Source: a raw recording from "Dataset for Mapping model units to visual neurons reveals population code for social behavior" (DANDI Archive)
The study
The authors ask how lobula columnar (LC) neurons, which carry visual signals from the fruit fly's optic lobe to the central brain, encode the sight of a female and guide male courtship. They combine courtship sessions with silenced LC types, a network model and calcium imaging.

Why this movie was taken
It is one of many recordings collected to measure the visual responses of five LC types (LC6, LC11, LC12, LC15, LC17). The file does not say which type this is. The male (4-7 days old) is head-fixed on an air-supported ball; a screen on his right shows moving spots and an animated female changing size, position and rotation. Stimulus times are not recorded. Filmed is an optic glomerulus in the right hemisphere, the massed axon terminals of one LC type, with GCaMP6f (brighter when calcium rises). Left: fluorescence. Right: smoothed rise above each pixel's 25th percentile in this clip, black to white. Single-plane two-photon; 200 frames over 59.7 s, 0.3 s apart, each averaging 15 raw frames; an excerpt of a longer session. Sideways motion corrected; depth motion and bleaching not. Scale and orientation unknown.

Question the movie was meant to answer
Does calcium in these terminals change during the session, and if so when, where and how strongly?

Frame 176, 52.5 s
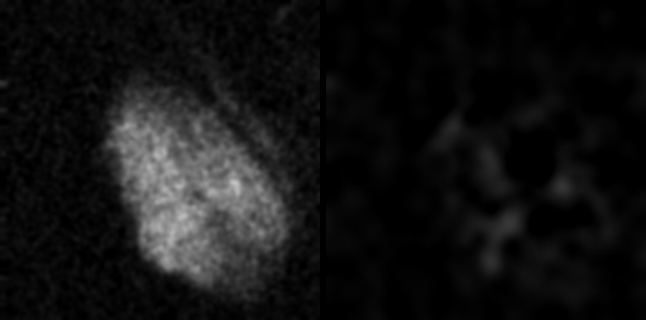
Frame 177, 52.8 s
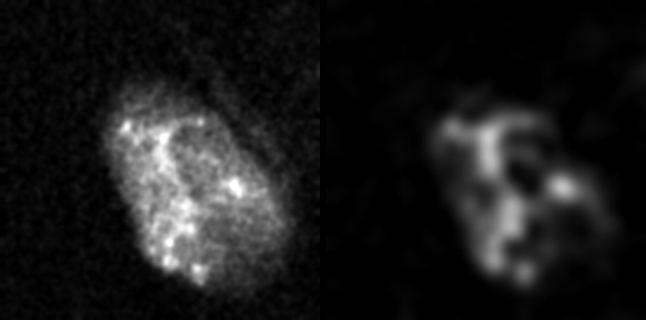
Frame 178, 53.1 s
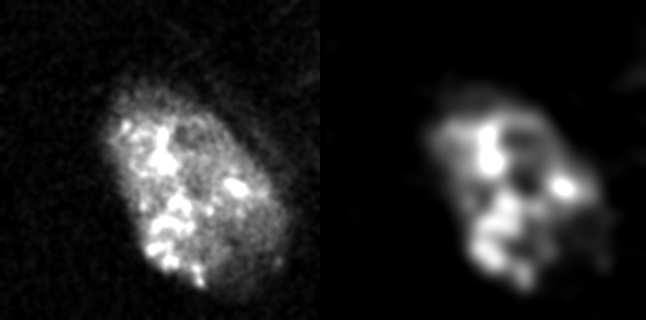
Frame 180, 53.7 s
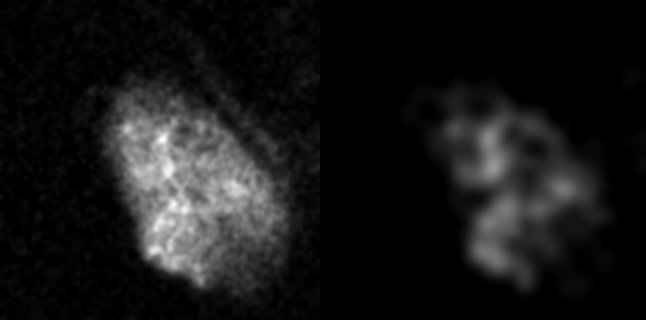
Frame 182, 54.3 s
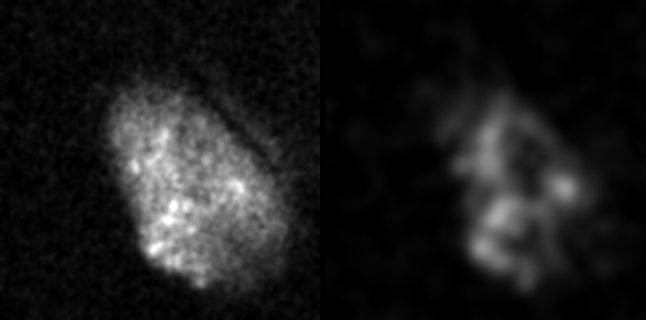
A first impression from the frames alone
Double calcium burst bracketing a partial dimming. Seen: GCaMP6f rises as the background light begins to fall (52.8-53.1 s), collapses by 53.7-54.0 s while the light is low and steady, and reloads in one frame at 54.3 s as the light returns, largely at the same sites, to about half the peak. The two larger, longer dimmings (about 6.0-7.8 and 12.0-13.8 s) end without a comparable second burst. Inference: the same LC axons may report both appearance and disappearance (or reversal) of a dark object, or rebound from inhibition. The contrast with full dimmings suggests that the offset response depends on object size, dark duration or motion, and not on light return alone.

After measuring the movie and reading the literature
Visual terminals burst again when the screen brightens
In a fly's visual relay, nerve endings that light up as the screen partly darkens light up again, about half as strongly, in the same 0.3-second frame in which the light returns; this happened in both partial dimmings found (one in each of two flies), and the likely but unlogged cause is a dark spot growing and then vanishing.

What cannot be tested comes first: there is no stimulus log and no cell type, and the clip averages 15 raw frames into each 0.3 s. Cause and mechanism below are inferred.

The terminals fire twice around a partial dimming. Fluorescence climbs from about 105 to 163 counts as the light falls, drops to 117 while it is low and steady, and returns to 137-138 in the frame where the light returns. With screen light subtracted this is +60, +16, +31, +33, against a quiet noise of 1.3; decay of the first burst would leave +8 and +4. The image shifts by no more than 0.6 px and a neighbouring strand is steady. Averaging hides the order of events within 0.3 s but cannot make a second peak; a single plane cannot wholly exclude depth motion, and the excerpt gives only one such event per fly.

The second burst re-lights much the same places at half strength (r 0.89, slope 0.52). Apparent differences between sites are no larger than those between consecutive frames of one burst, so I claim no removal-preferring terminals.

It repeats: 2 of 2 partial dims in the six movies, in two flies, show it (+61, +14, +36 in rec_16055798). Against a clean replicate, brain movement contaminates that fly's first burst and its two site maps match less well (r 0.61). After full dims a clear second burst follows only 1 of 9 and a small one another; seven show none or are unreadable. The reader's contrast therefore holds in this movie but not in rec_16055798, and no size or duration rule follows.

The source paper used a black spot enlarging to 90 degrees. At 80 degrees per second, with an assumed 2 s total, it fits both dips better than the 40-degree version. A plain darkening ramp fits equally well when duration is free, so the disc is plausible, not proven. The described 400 ms blank makes a next stimulus unlikely.

The likely account is ordinary: ON-OFF T2 and T3 cells feed several LC types, so ending a dark stimulus could excite the same neurons; rebound from inhibition would look the same. The nearest paper opened reports that LC6 does not respond to receding dark or bright looming discs, and uniform flashes drove no glomerulus in another survey; the passages read do not test abrupt removal. The source paper plots LC15's response to an enlarging spot (Fig. 2c caption), and its traces may already include this. Verdict: a real, twice-seen, unsurprising two-edged response of unproven cause.

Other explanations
1. Separate object or next stimulus at 54.3 s, about 10%. For: no log. Against: rise in the frame of light return in 2 of 2 partial dims; a 400 ms blank is described before each spot sequence, though the onset is only known to 0.3 s.
2. Fast contraction or reversal of the spot rather than removal, about 8%. Against: light returns across one frame boundary (3.88 to 7.62); described spots do not contract. Contraction under 0.3 s not excluded.
3. Light leak, about 1%: the step is about 4 counts and was subtracted, leaving +31.
4. Motion in depth, about 5%. Against in main: shift <=0.6 px, steady strand. But in rec_16055798 the first burst coincides with new processes entering at top right (4.7 to 31.5 counts, frames 75-78), so that burst's size and sites are unsafe; by its second burst this is back to 6.7-7.3. No volumetric data exist to exclude depth motion fully.
5. Slow indicator decay, under 1%: predicted +8/+4, observed +31/+33.
6. ON drive versus rebound from inhibition: a split within the best explanation, not separable.

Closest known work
Nearest opened: PMC7744102: LC6 glomerulus responds to dark looms and luminance-matched darkening, not to receding dark or bright looming discs. Same: darkening/expansion response. Differs: abrupt end evokes a burst here; cell type unknown, and removal is not recession.
PMC5293491 (opened): LC6/LC16 prefer dark looms; bright looms give little. No removal response in passages found.
PMC9651947 (opened): pan-glomerulus imaging; uniform +/-100% flashes drove no glomerulus. Compatible with edges mattering, and a caution against a pure-brightening account.
PMC9034759 (opened): T2/T3 are ON-OFF cells supplying several LCs. PMC10115446 (opened): T3 full-wave rectified, connects to LC11 and LC17. Both give the candidate mechanism.
PMC9849133 (opened): no relevant passage found.
Not checked: Klapoetke et al. 2022, cited but not found in the search; it may already show removal transients.
Left as new: only that a second burst at light return was seen in 2 of 2 partial dims in unnamed LC terminals.

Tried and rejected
Light leak, decay tail and sideways motion: rejected. Removal-preferring terminals: withdrawn after the within-burst control. Unique identification of the growing disc from the light trace: withdrawn, a ramp fits as well. Reader's rule that full dims lack a second burst: not general, 1 of 9 has a clear one. Site comparison in rec_16055798 (first v second burst r 0.61; partial v full first bursts r -0.17) goes against 'same sites' there, but brain motion confounds it. True light level in full dims: not recoverable, clipped.

